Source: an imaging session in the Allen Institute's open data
# The cells that fire when the screen is empty: layer 2/3 of visual cortex in a running mouse

Scattered among the neurons in this mouse's primary visual cortex were a few large, bright cell bodies, filled with calcium indicator where their neighbours showed only a thin ring. Such cells are often discarded as unhealthy. Here more than half of them carried a clear signal. They fired in bursts while the mouse ran in front of a blank grey screen, and they fell almost silent whenever a moving pattern filled it. When the pattern vanished they fired again, and in many of them the strength of that rebound depended on what had just been shown.

Their neighbours mostly did the familiar job of answering a few particular patterns. The same tissue therefore held a selective signal for what was present and a broad signal that strong patterns were absent. Running roughly doubled both.

## The circuit and the experiment

Layer 2/3 of primary visual cortex receives visual input largely through layer 4 and sends its output to other cortical areas. Its excitatory cells also receive signals about movement and arousal, and local inhibitory cells keep their firing sparse.

The animal was an adult female, 139 days old, whose Cux2 and Camk2a transgenes were meant to put the calcium indicator GCaMP6f into upper-layer excitatory neurons. She was head-fixed on a disc and had no task. She ran for about two-thirds of the 68-minute session, at a median of 37 cm/s. A two-photon microscope followed 563 cells at about 11 frames per second, in four sites each 400 µm across, with two planes per site.

For ten minutes, small striped patches mapped the part of the screen that each cell watched, its receptive field. Then came 1,500 full-screen drifting gratings at 80% contrast, each lasting one second and followed by 1.25 seconds of grey. There were 100 kinds, combining four orientations, five stripe widths and five drift rates. The logged stimulus times ran a constant second behind the cells' responses and have been shifted to match, so absolute latencies are approximate.

The 522 ordinary-looking cells behaved much as expected. Of these, 81% distinguished among the gratings and 39% had a detectable receptive field. In 223, called the tuned cells below, the choice of grating explained more than a tenth of the variation in response. A typical tuned cell gave more than half its best response to only three of the 100 gratings.

## 1. Many bright, filled cells are active on grey and silenced by gratings

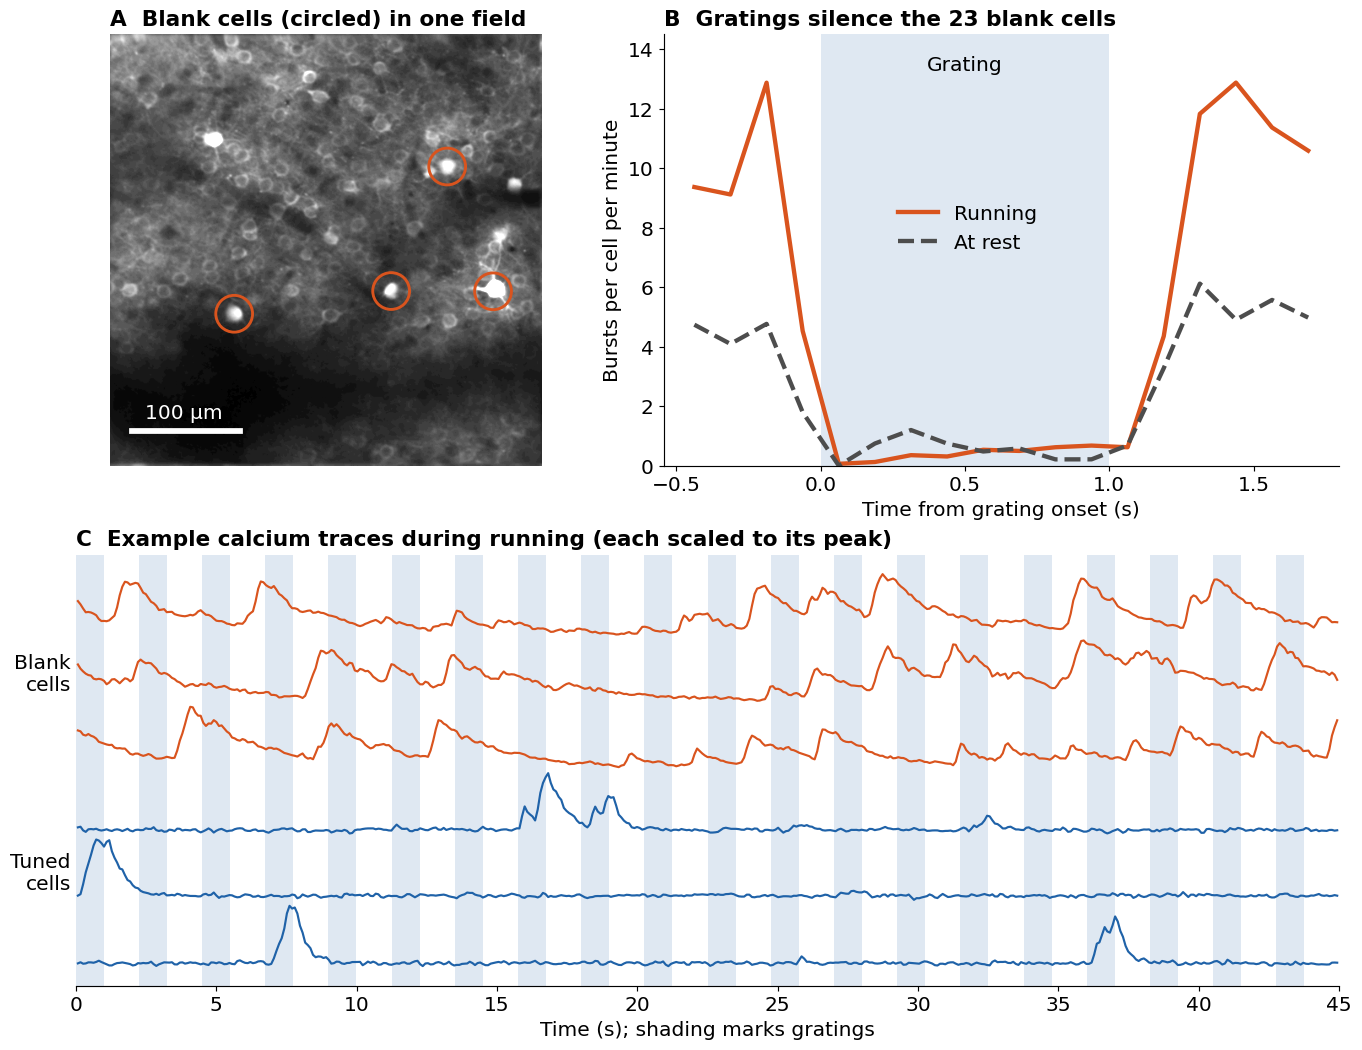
Forty-one cells looked filled in the time-averaged image. They looked larger than the rest, 17 µm across against 13, and their calcium signals took 0.9 seconds to fall by half, against 0.4. Gratings suppressed 23 of the 41, or 56%, compared with 16% of ordinary cells. I will call these 23 the blank cells. All four sites contained some. Activity itself brightens a cell, but even among cells picked for their brightness in quiet moments, about 40% were suppressed.

During running, a blank cell produced on average 8.7 bursts per minute of grey and 0.5 per minute of grating. A burst here means a large, abrupt rise in calcium, timed to about 0.2 seconds, which is why the curve in panel B starts to drop just before the grating. Grey took up 56% of the time but held 94% of the bursts. The suppressed ordinary cells were far quieter, with about one burst per minute of grey.

The blank cells did not merely mark the end of each stimulus. In the minute after the last grating, with the mouse still running and the screen presumably grey, they kept going at 8.4 bursts per minute in the first half and 8.0 in the second. Suppression was also nearly indiscriminate. All 100 gratings lowered the group's average calcium, although the finest stripes let more bursts through, 1.5 per minute, as did the slowest drift, 1.2.

Stray light and tissue movement are poor explanations. The raw brightness of these cells fell about 7% during a grating, while the tissue around them dimmed by only 0.6% and the other filled cells slightly brightened. All 23 remained suppressed after stricter removal of the surrounding glow, and in both halves of the session.

The probable mechanism is a steady excitatory drive that is cancelled by inhibition pooled from many differently tuned neighbours. Pooling would explain why almost any grating works. Cells suppressed by contrast are known in this layer, among both excitatory cells and the inhibitory cells that express vasoactive intestinal peptide, or VIP (Millman and colleagues, eLife, 2020). Many of those respond well to faint gratings, which were never shown here. The surprise is that a cell's appearance predicted the behaviour.

## 2. The silencing is local, and the rebound briefly reflects the vanished grating

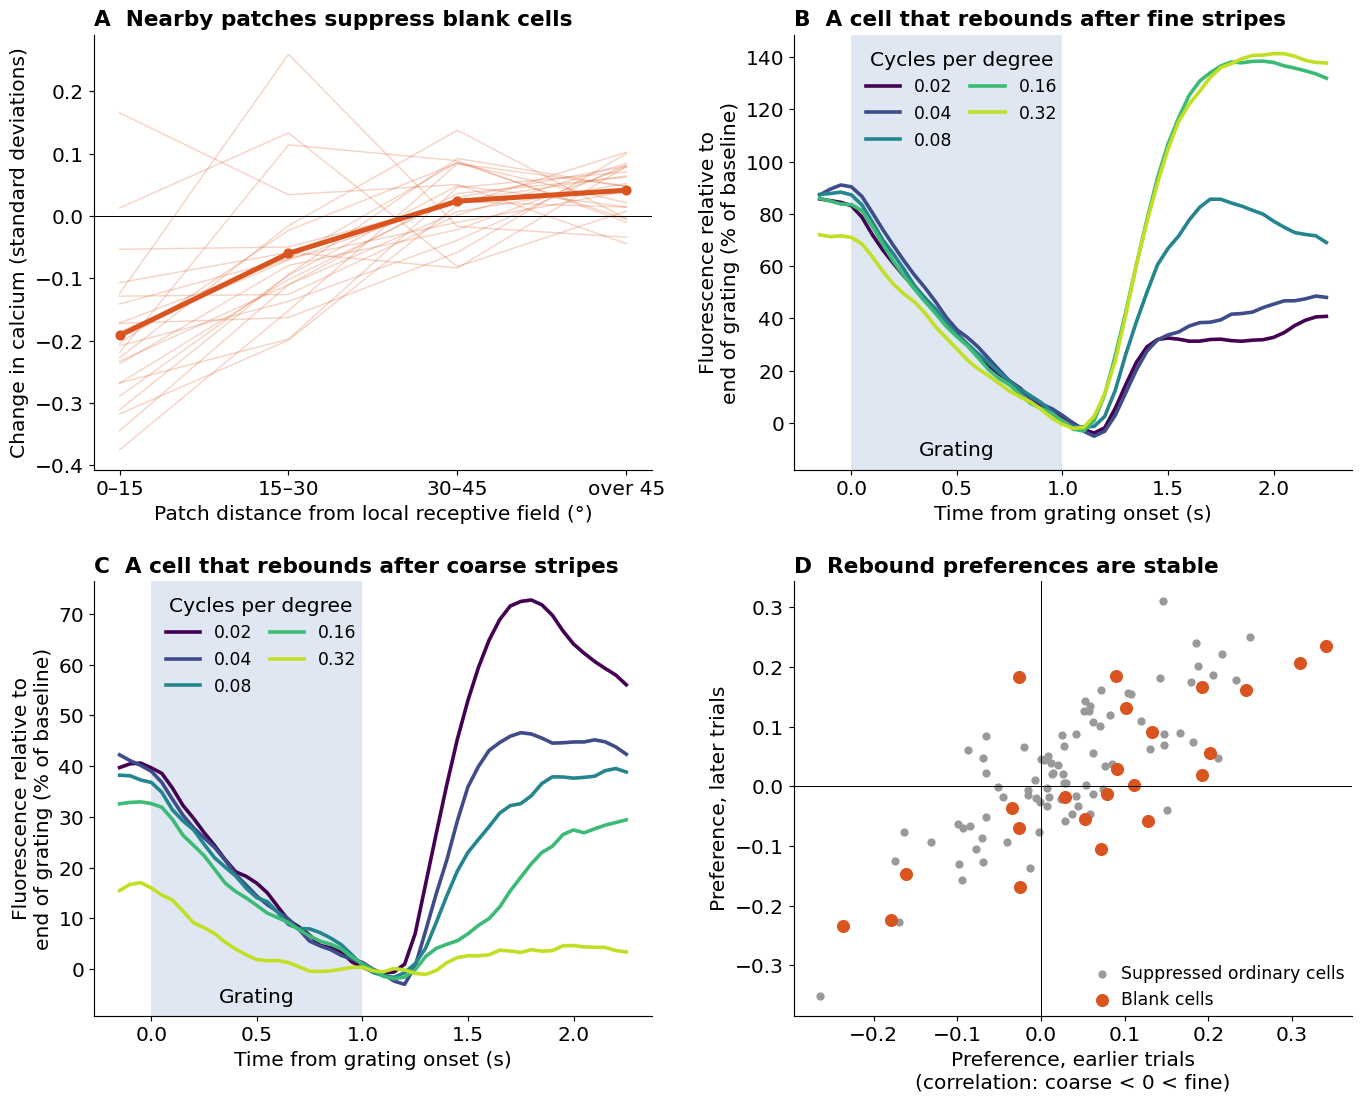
A blank cell watches its own part of the screen. Small patches within 15° of its site's receptive field lowered its calcium, patches 15–30° away did so about a third as strongly, and more distant patches did not (panel A, where thin lines are single cells). Near patches were more suppressive than far ones in 21 of the 23 cells. A general startle or change in alertness would not follow the visual map in this way.

After a full-screen grating ended, calcium began to climb again within about a quarter of a second. In 13 of the 23 cells, the size of this rebound depended on the width of the stripes that had just disappeared. Nine rebounded more after fine stripes and four after coarse ones. The cell in panel B declined almost identically during all five stripe widths, yet rebounded four times more strongly after the finest than after the coarsest. The cell in panel C rebounded least after the finest, which had also suppressed it least. Drift rate affected the rebound in about a third of the cells, and orientation in very few.

The stripe preferences were stable, correlating at 0.79 between earlier and later trials (panel D). They held after allowing for running speed and for the calcium left over from before. On held-out trials, the rebounds of the 23 cells revealed whether the stripes had been fine or coarse 75% of the time, where chance is 50%. Their signals during the grating did about as well, 73%, once leftover calcium was allowed for. The effect was not peculiar to filled cells, since 34 of the 84 suppressed ordinary cells showed it too.

The trace was short-lived. Fresh rises in calcium told fine from coarse 73% of the time early in the gap but only 55% a second after the grating. The curves stay apart for longer because calcium clears slowly. My guess is that the inhibition differs with stripe width, and that in a fully silenced cell the difference becomes visible only on release, either as an intrinsic rebound or because the inhibitory inputs have tired. Adaptation in the retina or thalamus could produce the same result.

## 3. Running amplifies both signals

Tuned cells answered their preferred gratings 2.4 times more strongly during running than at rest, and 197 of the 223 changed in that direction. Sliding the running record out of register with the neural record never produced a ratio much above 1.4. Even when preferred gratings were chosen from resting trials alone, running doubled the response.

The extra activity carried information. The ordinary cells together identified which of the 100 gratings was on the screen in 60% of held-out running trials and 19% of resting trials. Part of that gap may reflect the larger number of running examples. With equal numbers, orientation was still read correctly 85% of the time during running and 65% at rest, against a chance level of 25%.

Blank cells gained by a similar factor, from 4.0 bursts per minute of grey at rest to 8.7 during running. Their rate rose with speed and levelled off near 10 above 30 cm/s. Running did not help them escape a grating, during which they stayed well below one burst per minute in either state.

The boost to visual responses during locomotion is well established (Niell and Stryker, Neuron, 2010), and is usually attributed to neuromodulators and a release from inhibition. The blank cells also resemble "mismatch" neurons, which fire when a running mouse stops receiving visual motion and have been read as signalling a failed prediction. But the gratings here were never linked to the mouse's steps, and blank cells still preferred grey when she stood still. That fits the simpler account of Muzzu and Saleem (Cell Reports, 2021), in which a sensory preference is multiplied by running.

## 4. The two populations move in opposite directions as the gratings begin

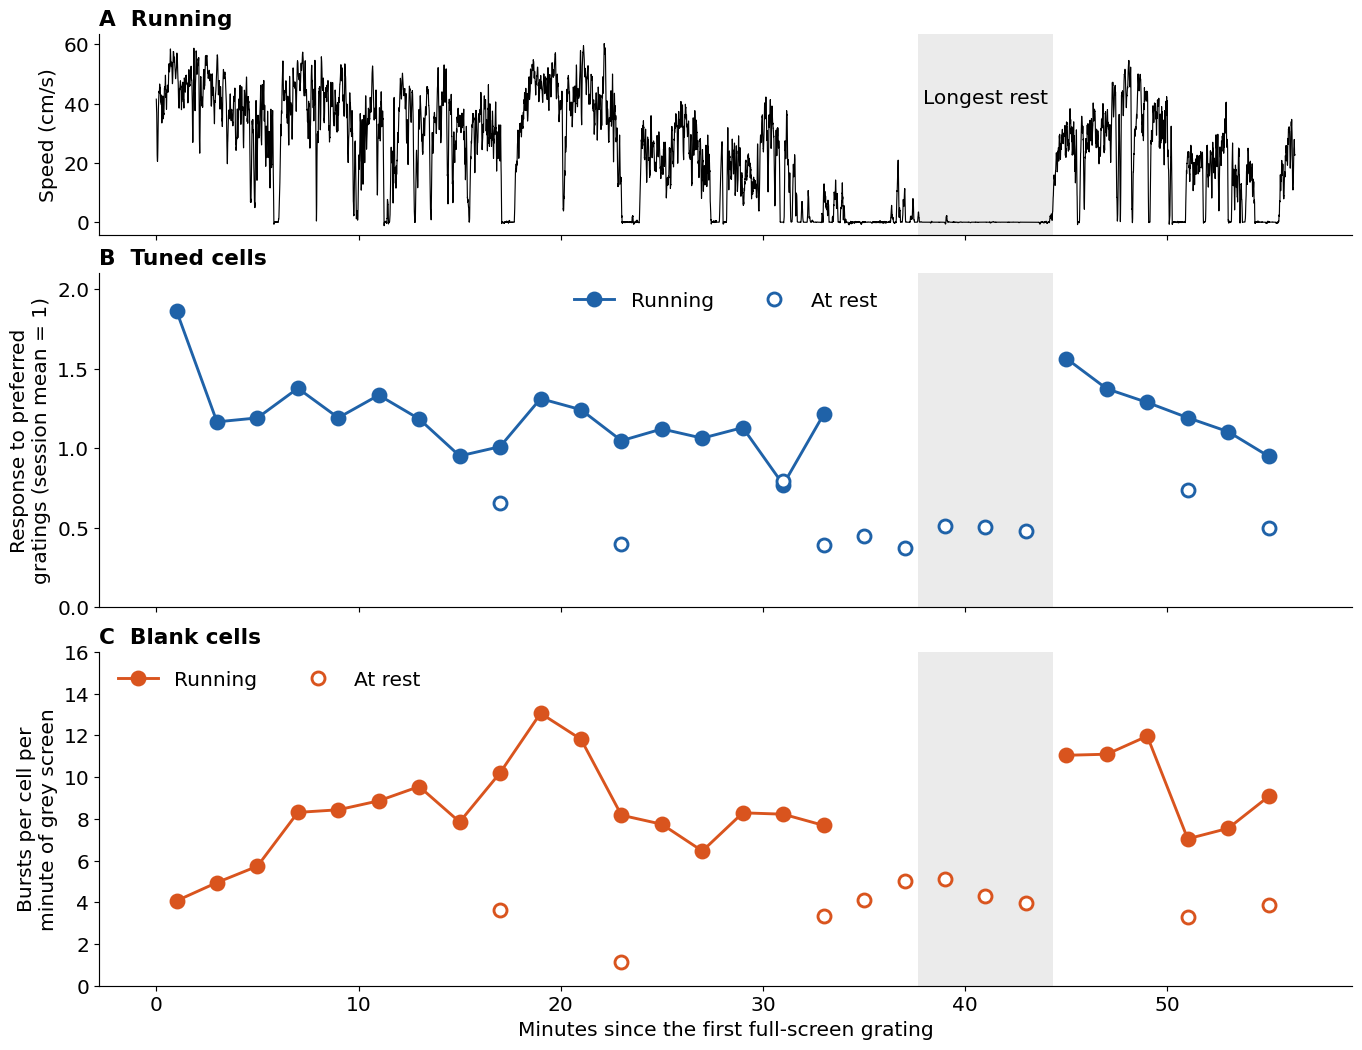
When the full-screen gratings began, tuned cells responded at 1.86 times their session average. Within a few minutes they had settled to about 1.17, a fall of 37%, counting running trials only. The fall was clear at three of the four sites and remained when running speeds were restricted to a common range.

Blank cells moved the other way, and more slowly. They burst 14 times per minute in the ten seconds of grey just before the gratings started. Their rate in the grey gaps then dropped to 4.1 over the first two minutes and climbed to 9.3 between the tenth and thirtieth minutes, rising in 22 of the 23 cells. Bleaching would not push two intermingled populations in opposite directions, although blank-cell bursting had already been creeping up during the patch mapping.

The tempting explanation is that a new kind of stimulus drives the tuned cells hard, that they recruit inhibition lasting into the gaps, and that the blank cells are freed as this drive habituates. But blank cells were no quieter after strong tuned responses, with a trial-to-trial correlation within 0.1 of zero. The mouse had also ended a two-minute rest just 34 seconds before the first grating, and a later rest was followed by a similar surge with familiar gratings. When she set off after nearly seven still minutes, tuned responses reached 1.45, up from 1.08 before the rest, and fell back within ten minutes. Fading arousal could therefore explain much of the early fall. Blank cells were strong on that later occasion too, at 11.3 bursts per minute, so their early dip is the better candidate for an effect of novelty.

Tuned cells showed no detectable adaptation from one grating to the next. Their response was 1.27 after a grating of the same orientation and stripe width, and 1.22 after one that differed in both. Any specific fatigue from one second of stimulation was small by the end of the gap.

## 5. The cortex changes state as running starts and stops

Across 27 starts from at least five seconds of rest, neither population built up activity in the preceding seconds. Ordinary cells brightened within the first second of movement, leading the wheel by a few tenths of a second at most. About 85% of that brightening was shared with the surrounding tissue, but the cells' own bursts also roughly doubled. Blank cells climbed for about six seconds, partly because their slow calcium signals accumulate.

The return to rest was quick. Within three seconds of a stop, tuned responses were already down to 0.50 of their session average. After more than thirty seconds of stillness they were no different, at 0.52.

One start was more gradual. For the last 40 seconds of the longest rest, the disc trembled but barely advanced, and tuned responses rose from 0.47 to 1.18. However, the last four of these 17 trials came with the mouse's first steps. Before those steps responses were roughly 0.9, against about 1.5 in the run that followed and 0.6 during fidgeting at other times. This single episode hints that arousal can supply part of the boost without locomotion, but no pupil measurement was available to confirm this.

## 6. Particular cells fluctuate together across separate sites

Once the stimulus, running speed and slow drift were accounted for, the tuned cells were nearly independent. Their trial-to-trial fluctuations correlated at 0.012 within a site and 0.005 between sites. Pairs that preferred similar gratings shared more, 0.064 and 0.043. Similarity of tuning thus mattered more than being neighbours, as expected if like-tuned cells share inputs or a common fluctuating gain.

Blank cells were more tightly linked. Their calcium levels on grey correlated at 0.08 within a site and 0.04 between sites, at least twice the values for ordinary cells in the same intervals. Yet they did not form a single chorus. Pairs in different sites ranged from −0.21 to +0.39, and these partnerships lasted. The pattern across 194 such pairs correlated at 0.61 between earlier and later trials, or about 0.4 for bursts alone, whereas shuffled records rarely exceeded 0.17. The ten strongest early partnerships averaged 0.19 later, against 0.03 for all such pairs.

Cells in separate sites cannot be one neuron seen twice, and a uniform arousal signal would not readily make some pairs alternate. Subsets of blank cells may receive different long-range inputs. They may instead respond differently to something unmeasured, such as gaze direction or pupil size.

## 7. Cells facing forward prefer finer stripes

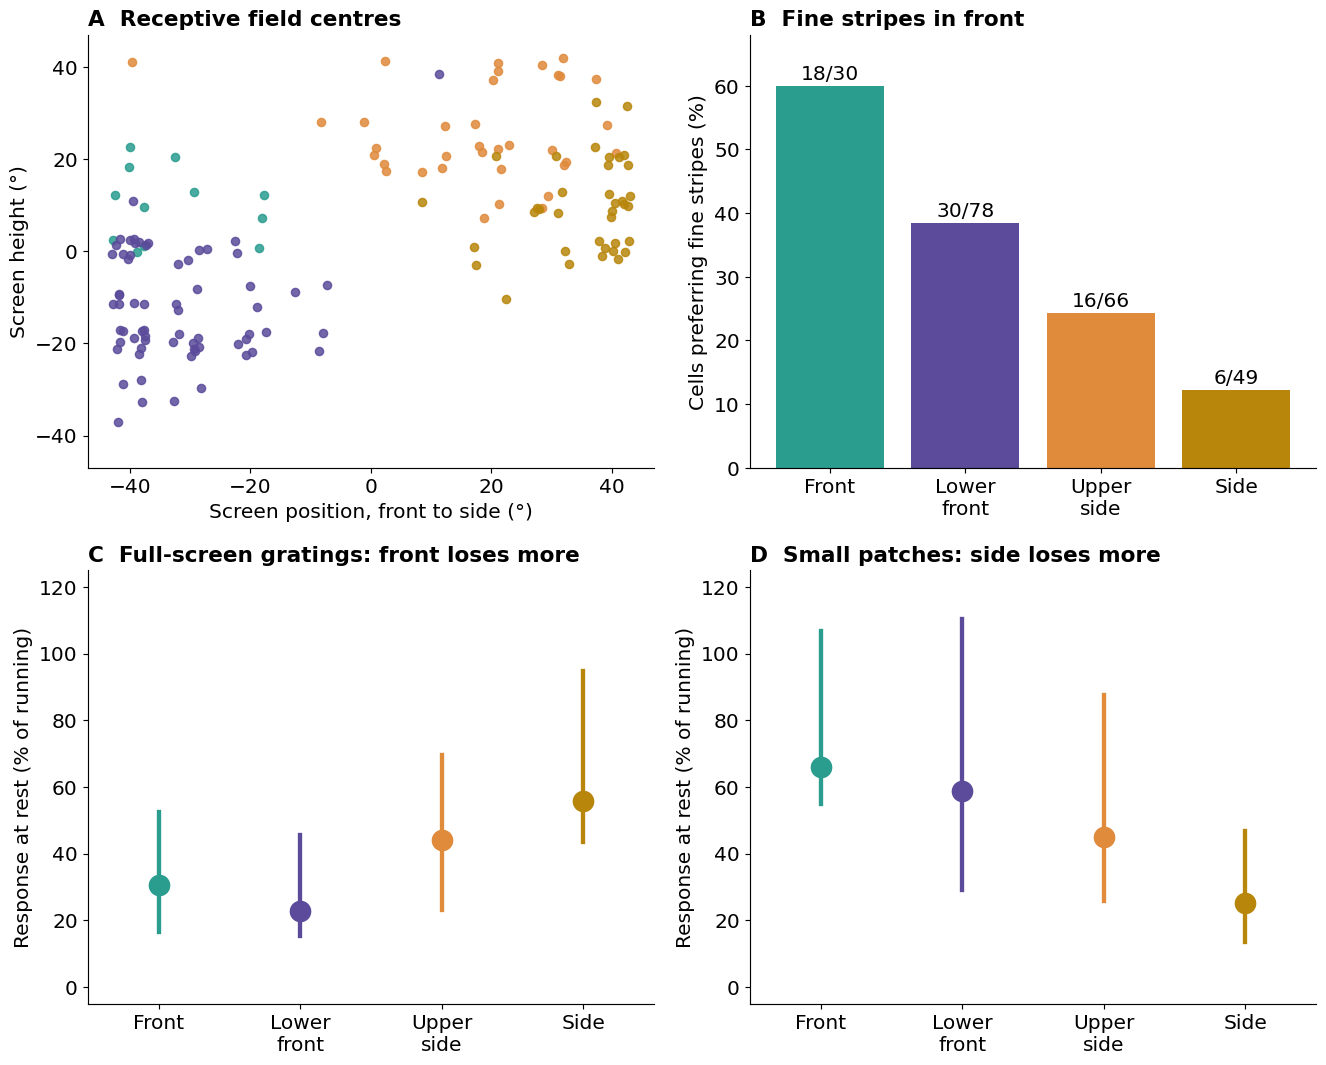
The four sites watched different parts of the screen, spanning about 80°. Two looked toward what I take to be the front of the mouse, assuming the usual screen arrangement, and two looked to the side. In the frontal sites, 44% of tuned cells preferred the two finest gratings, 0.16 or 0.32 cycles per degree. In the side sites only 19% did. The difference appeared in both sets of imaging planes and held during running alone.

Other work has found a region of enhanced spatial resolution in front of and slightly above the mouse (van Beest and colleagues, Nature Communications, 2021). The preference for fine stripes may reflect that specialisation, but four sites in one mouse cannot establish a gradient, and screen geometry could contribute.

The sites also differed in what they lost when the mouse stopped, though not consistently. With full-screen gratings, the median frontal cell kept 25% of its running response, against 51% at the side, and cells preferring coarser stripes showed the same difference. With small patches the order reversed, to 63% in front and 34% at the side, measured mostly in one two-minute rest (panels C and D show medians and the middle half of cells). Frontal cells are therefore not simply more dependent on running. Running may alter suppression from the surrounding scene differently across the map, or the eye or eyelid may have shifted at rest. Both are guesses.

## What are the blank cells?

Their identity is the main open question. They could be excitatory cells overloaded with indicator. A filled nucleus and slow signals are recognised signs of overload, and cells that are active whenever a mouse runs without seeing much might be especially prone to it. Overload could also have altered their firing. Against a pure artefact stand their orderly receptive fields and the ordinary-looking cells that show weaker versions of the same behaviour.

Alternatively, they could be inhibitory cells labelled unintentionally. Several had dendrites radiating in different directions, and activity that rises with running and falls with high contrast is characteristic of VIP cells. Only staining could decide between these possibilities.

Depth seems to matter too. Blank cells made up 21 of the 27 filled cells in the planes logged at 134–150 µm, but only 2 of the 14 in those logged at 232–250 µm, where filled cells were suppressed about as often as ordinary ones. However, some of the supposedly deeper planes look like the cell-poor border with layer 1, so the depth labels may be reversed. The session shows that blank cells were concentrated at one level of layer 2/3, but it cannot say with confidence which.

